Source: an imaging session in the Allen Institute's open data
# Inhibitory neurons in the visual cortex of a mouse that brakes instead of licking

By the score of her task, this mouse saw almost nothing. She could earn water by licking when a striped pattern changed orientation, and in an hour she did so once. Her legs tell a different story. She ran for more than a kilometre, and at about half of the changes that she met on the run she braked hard, often to a standstill, and then ran on. The inhibitory neurons of her visual cortex did better still: they marked nearly every change, whether she braked or not.

Because she ran steadily and drank only about every two minutes, the session also exposes the slow life of cortical inhibition. Each stop for a drink turned most of the cells down for many seconds. A third of the cells preferred an empty screen to the stripes, and sometimes switched on together for no visible reason. Four cells held plateaus of activity for up to three minutes.

## The circuit and the experiment

Inhibitory interneurons are a minority of cortical neurons, but they control when and how strongly the excitatory majority fires. Other work divides them into a few families. Parvalbumin (PV) cells inhibit the cell bodies of excitatory neurons, and somatostatin (SST) cells inhibit their dendrites. VIP cells mainly inhibit other interneurons, and they and SST cells suppress each other. Neurogliaform cells, common near the surface, spread a slow and diffuse inhibition.

Here the calcium indicator jGCaMP8s was targeted to all of these families at once, in a female mouse six and a half months old. The recording followed 875 cells in primary visual cortex, in eight planes from 37 to 300 µm deep, spanning roughly layers 1 to 3. Each plane was 400 µm wide and was imaged 9.5 times a second. Activity is given as percentage change in fluorescence (ΔF/F). A mesh of inhibitory fibres glows around every cell, and removing this background fully gives a stricter count of responding cells. The families cannot be told apart in this recording, so any family name attached to a finding is a guess.

The mouse was head-fixed on a running disc, at an early stage of training in a change-detection task (Garrett et al., 2020). A grating flashed for 250 ms every 750 ms, 4,804 times in all. Its orientation turned by 90 degrees on 328 occasions, typically 9 s apart. She received free water at the first five changes and then after every ten misses, 33 free drops in all. The screen was blank for 20 s before and after the flashes. Responses begin almost at the recorded flash onset, too early for vision, so delays measured from the screen are probably a few tens of milliseconds too short.

## 1. Interneurons mark nearly every change, and the legs follow half

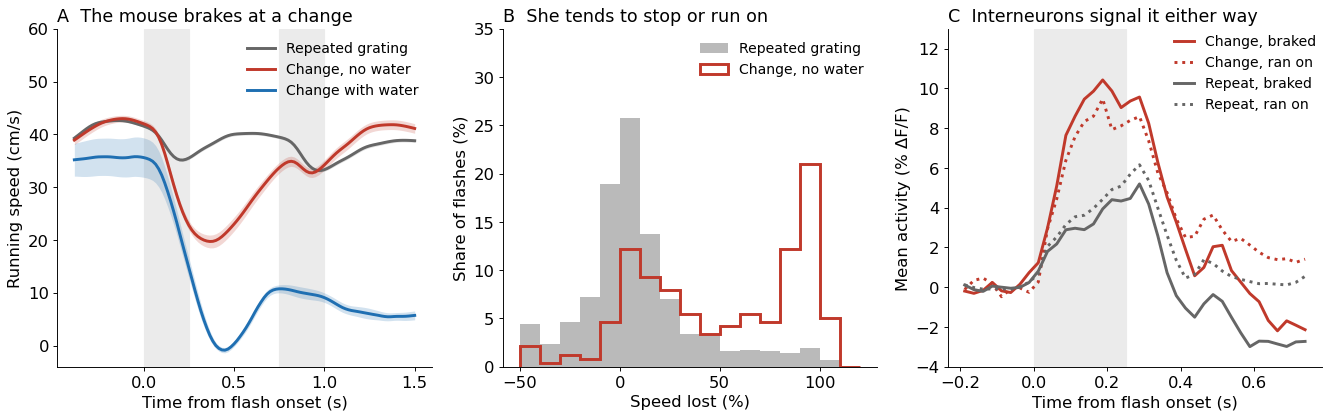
Of 295 changes that came without free water, one drew a lick in time. Yet when the mouse was running, she lost more than half her speed at 53% of 238 unrewarded changes, against 9% of repeated flashes, which usually slowed her only slightly (panels A and B; grey bands mark flashes). Braking began about 120 ms after the new grating appeared, and she was back near full speed within 1.5 s.

The interneurons doubled their response at a change, from 4.2% to 8.3% ΔF/F. The response grew reliably in 53% of cells (35% with background removed) and shrank in 1%. The extra activity reached half its height about 70 ms after onset, some 140 ms before the slowing did. By the second flash of the new grating it was gone.

This was a visual signal and not an echo of the movement (panel C). Changes that she ran through evoked 7.6%, and changes at which she braked evoked 8.7%. Braking at a repeated grating brought only 3.6%. On trials it had not been fitted to, a readout of the population caught 237 of the 238 changes when allowed the same 9% of false alarms as her legs.

The cortex and the legs were loosely linked. In the first 100 ms, before braking began, the response was already slightly larger on changes that ended in braking (4.3% against 3.7%). But she braked at only 35% of changes in the minute after a drink and at 65% of later ones, while the neural response was 8.3% in both. Braking also waned from 63% of changes in the first third of the session to 43% in the last, a loss confined to that minute after drinking, while the neural response held steady (8.2% and 8.7%). What limited her behaviour was evidently not the information in this part of cortex.

The likely mechanism of the change signal is adaptation. On this account, repetition weakens the inputs tuned to one orientation, the new orientation arrives through rested inputs, and interneurons pool the result. Synaptic depression has been proposed as the memory that solves this task (Hu et al., 2021). That braking grew as the next free drop came due hints at a first learned expectation of water, but an orienting reflex damped by a recent drink would look much the same.

## 2. The end of a flash sets off a dip and a rebound

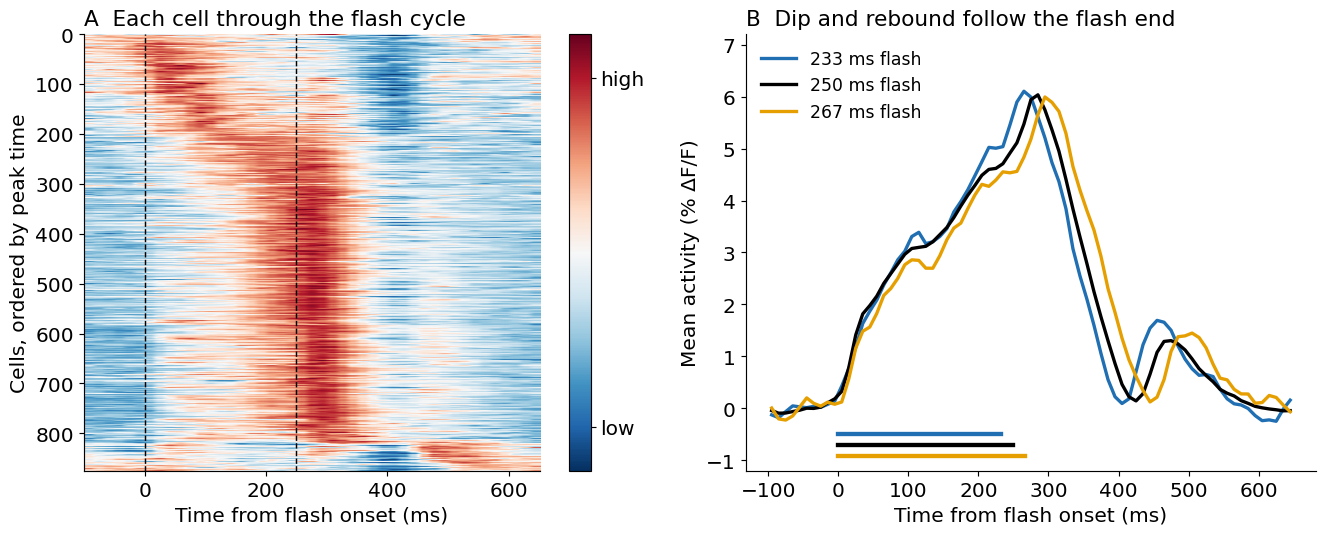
Almost every cell, 860 of 875, followed the flash cycle. Ten of the 15 exceptions lay in the top two planes, and only two cells were also indifferent to changes, water, running and the blank screen. Flashes raised activity in 80% of cells and lowered it in 8% (56% and 19% with background removed). The response was widespread but uneven, with the strongest tenth of the cells supplying 38% of it. Its median swing grew from 3% ΔF/F in the top plane to about 10% from 193 µm down. Only 21% of cells reliably favoured one orientation, yet together the cells identified the orientation on 99% of flashes.

The timing is more surprising. Half of the cells peaked in the 50 ms after the grating vanished (panel A). Mean activity then fell to a trough about 175 ms after the end of the flash and rose again some 40 ms later. The same sequence appeared when the mouse stood still.

An accident of the display shows what triggers it. About 800 flashes ran one screen refresh short or long. For flashes of 233, 250 and 267 ms, the trough came at 405, 425 and 445 ms after onset (panel B). The dip is therefore timed from the disappearance of the grating.

About a third of the cells showed the rebound, but so did the mesh of inhibitory fibres around them. With that background fully removed it remained in 21%, so it is best regarded as an event of the local network. Peak and rebound lie about 180 ms apart, close to one cycle of the 5 Hz rhythm that familiar stimuli evoke in mouse visual cortex (Gao et al., 2021). A plausible guess is that the offset triggers a volley, then a pause, then one damped beat of that rhythm.

## 3. Stopping to drink turns most interneurons down

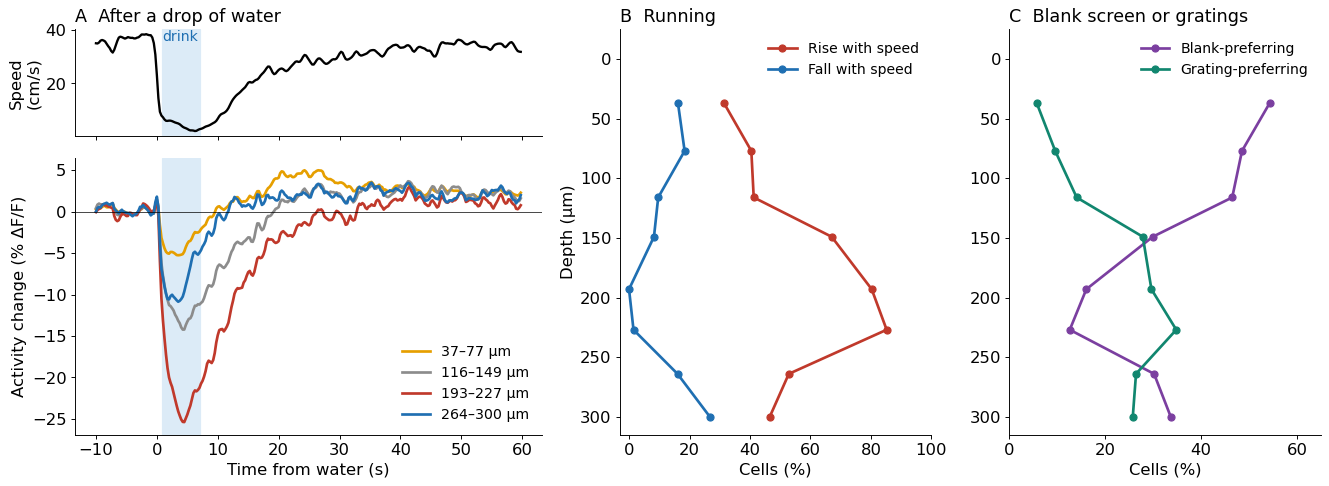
Water stopped the mouse within half a second. She began to lick after about 0.8 s, finished at about 7 s, and resumed running after a median of 16 s. Between 2 and 5 s after the drop, 77% of interneurons were less active than before (59% with background removed) and 4% were more active. The population fell by 13% ΔF/F on average, and it fell after every one of the 29 well-separated rewards. The decline deepened for about 4 s (panel A), too slowly for a jolt of the brain at the moment of stopping.

Much of this is probably the loss of running, but stillness may not be the whole explanation. Mean activity stood at 11% during running, 2 to 5% during stillness without licking, and −1% during drinking, although most stillness also followed water. The flash response shrank to about 40% of its running size during drinking, and further during plain stillness. Even while she drank, the cells identified the orientation on 99% of flashes.

One expected signal was missing. Reward rapidly recruits most VIP cells across the cortex in mice learning an auditory task, although more slowly in visual cortex (Szadai et al., 2022). Here, in the first second, only three cells responded more to a change with water than to a change at which the mouse merely braked. A later rise did occur: 155 cells (18%) stood above their earlier level 8 to 20 s after the drop. About half of these generally favoured slow speeds, so the rise could reflect either reward or rest.

Running is known to raise the activity of PV, SST and VIP cells during visual stimulation (Pakan et al., 2016). The simplest account is that stopping to drink withdraws this drive, perhaps along with the arousal that accompanies it.

## 4. Running has its firmest hold about 200 µm down

Across the population, 55% of cells rose with running speed and 12% fell. Cells largely kept their habits through the hour, with a correlation of 0.92 between the two halves of the session. Much of this coupling came from the pauses for water: leaving out the 30 s after each drop, 34% rose and 19% fell.

The two kinds were unevenly layered (panel B above). At 193 and 227 µm, 83% of cells rose with speed and only 2 of 216 fell. In the top two planes, 37% rose and 17% fell. In the bottom two, the mixture returned, with 50% rising and 21% falling. The drop during drinking had the same profile: 5% ΔF/F at the top, 24% in the middle band and 10% at the bottom. The band also stood out away from water, when 60% of its cells rose with speed, against 18% at the top and 33% at the bottom.

The deepest planes were imaged simultaneously with the shallowest, so leaked signal could have made them look alike. But deep cells that fell with speed were no more likely than their neighbours to lie beneath a shallow cell (23% against 21%). The middle band remained when background fluorescence was fully removed.

The effect of running on PV cells is known to vary with depth, but in that work, done with a grey screen, cells deeper than 300 µm were the more often excited (Dipoppa et al., 2018). It does not predict a reversal below a middle band. One guess is that the band is rich in PV and SST cells whose visual drive is amplified by running. Each depth was sampled by a single field, so the pattern needs confirming in other mice.

## 5. A third of the cells prefer a blank screen

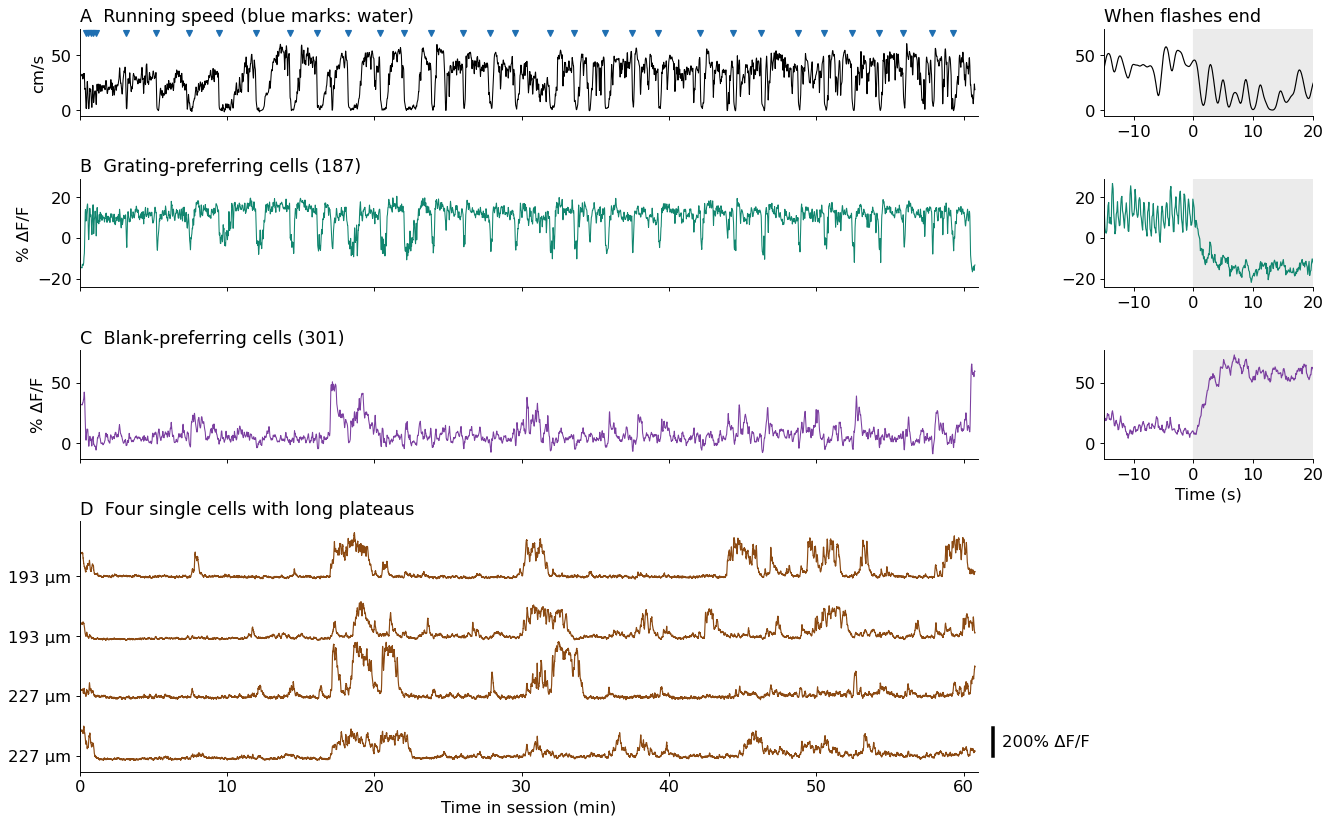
When the flashes ended, the cells moved apart, forming a continuum with a group at each end (right-hand panels). In 301 cells (34%), activity climbed over about 3 s and stayed high, a median of 38% ΔF/F above its level during running with gratings. In 187 cells (21%) it fell, by a median of 23%. These counts include only cells that had leaned the same way on the blank screen an hour earlier, as 82% of all risers and 90% of all fallers had. Across all cells the two blank periods gave similar patterns (correlation 0.67).

The mouse slowed during the final blank, but slowing alone does not explain the difference. During the opening blank she ran at 31 cm/s, near her usual pace. The grating-preferring cells were just as low then. The blank-preferring cells were high, and dropped by about 30% ΔF/F within 4 s of the first flash.

Blank-preferring cells made up 51% of the top two planes, 14% of the middle band and 32% of the bottom two (panel C of the previous figure). A single flash barely moved them. The typical cell rose by about 1% ΔF/F, and even that vanished with background removed. It seems to be the continuing train that holds them down, with the half-second gaps too short to release them.

VIP cells are known to be suppressed by high-contrast gratings, which SST cells favour (Millman et al., 2020). It is tempting to read the two groups as VIP cells held down by SST cells. The blank-preferring group is probably broader than that, because it includes half of the cells in layer 1, where other families are common.

## 6. The blank-preferring cells share a state of their own

During the task the two groups answered to different things (panels B and C). Gratings, running, licking and water predicted 67% of the variation in the grating-preferring group from one flash cycle to the next. They predicted less than 10% for the blank-preferring group.

The unexplained activity was strongly shared. With stimulus and behaviour accounted for, pairs of blank-preferring cells still correlated at 0.28, against 0.08 for pairs of grating-preferring cells. Correlation across the population barely fell with distance, from 0.14 within 50 µm to 0.12 beyond 300 µm. For the typical cell, neurons in other planes predicted 48% of its variation, and stimulus and behaviour predicted about a tenth.

Eight times, for 5 to 41 s, the blank-preferring group surged past a third of its blank-screen level while the gratings kept flashing. Cell by cell, the surges resembled the response to a blank screen (correlation 0.75). Running speed was ordinary during them (38 against 39 cm/s on running flashes). So, nearly, was vision: the flash response of the grating-preferring cells slipped only from 9.6% to 8.3%, and orientation remained readable on 99% of running flashes. In the largest surge, at 17 minutes, that response was briefly halved, around a stop with licking.

There was only a weak see-saw between the groups. Pairs drawn across them correlated at 0.03, and the two group averages at about −0.2 once the shared background was removed. During a surge the grating-preferring cells fell by 3% ΔF/F or less, against 23% on the blank screen. Release from those cells is therefore unlikely to be the whole cause, and a common outside input may contribute. Acetylcholine is a candidate, since the way interneuron subtypes follow brain state is related to their cholinergic receptors (Bugeon et al., 2022). No measurement of the pupil or eyelid was available, so arousal remains a guess.

## 7. Four cells hold plateaus for minutes

Four cells, at 193 and 227 µm, stood out for the length of their active spells (panel D). They stayed quiet for many minutes, then rose to between two and four times their usual brightness and remained there, apart from dips of under 10 s. Together they produced 21 plateaus longer than 20 s, with a median length of 70 s and a maximum of 177 s. They may be the extreme of a wider tendency: more than a dozen other cells had such a spell, though none for much over a minute.

The surrounding tissue brightened by only 1 to 6% at these times, and the cells were nearly indifferent to running speed. Plateaus tended to begin when the blank-preferring group was active (p ≈ 0.005 against shifted timings), and the four schedules were partly shared. At least one cell was on for 28% of the session. For half of that time two or more were on together, twice what chance would give, and for the other half one was on alone. A shift of focus would not easily give that pattern.

A shared trigger followed by a response of each cell's own length suggests a switch inside the cell. Some interneurons, especially neurogliaform cells, can be pushed by sustained excitation into "barrage firing", which outlasts its cause, sometimes by minutes (Suzuki et al., 2014). The plateaus could be a natural instance of it. They could also be prolonged calcium elevations without matching spikes, or a sign of unhealthy cells, although all four returned to baseline repeatedly and still followed the flashes.

## What this session adds

In this one mouse, the interneurons of visual cortex carried a fast and nearly faultless report of change while the rewarded response was all but absent. Licks alone would have hidden both that report and the animal's own reaction to it. Around the fast signal, the interneurons were organised by slower influences: a running-linked drive strongest in a middle band, a suppression of many superficial cells by continued stimulation, and a shared state that the measured behaviour did not explain. Which molecular families fill these roles, and whether the braking later turns into licking, remain open.

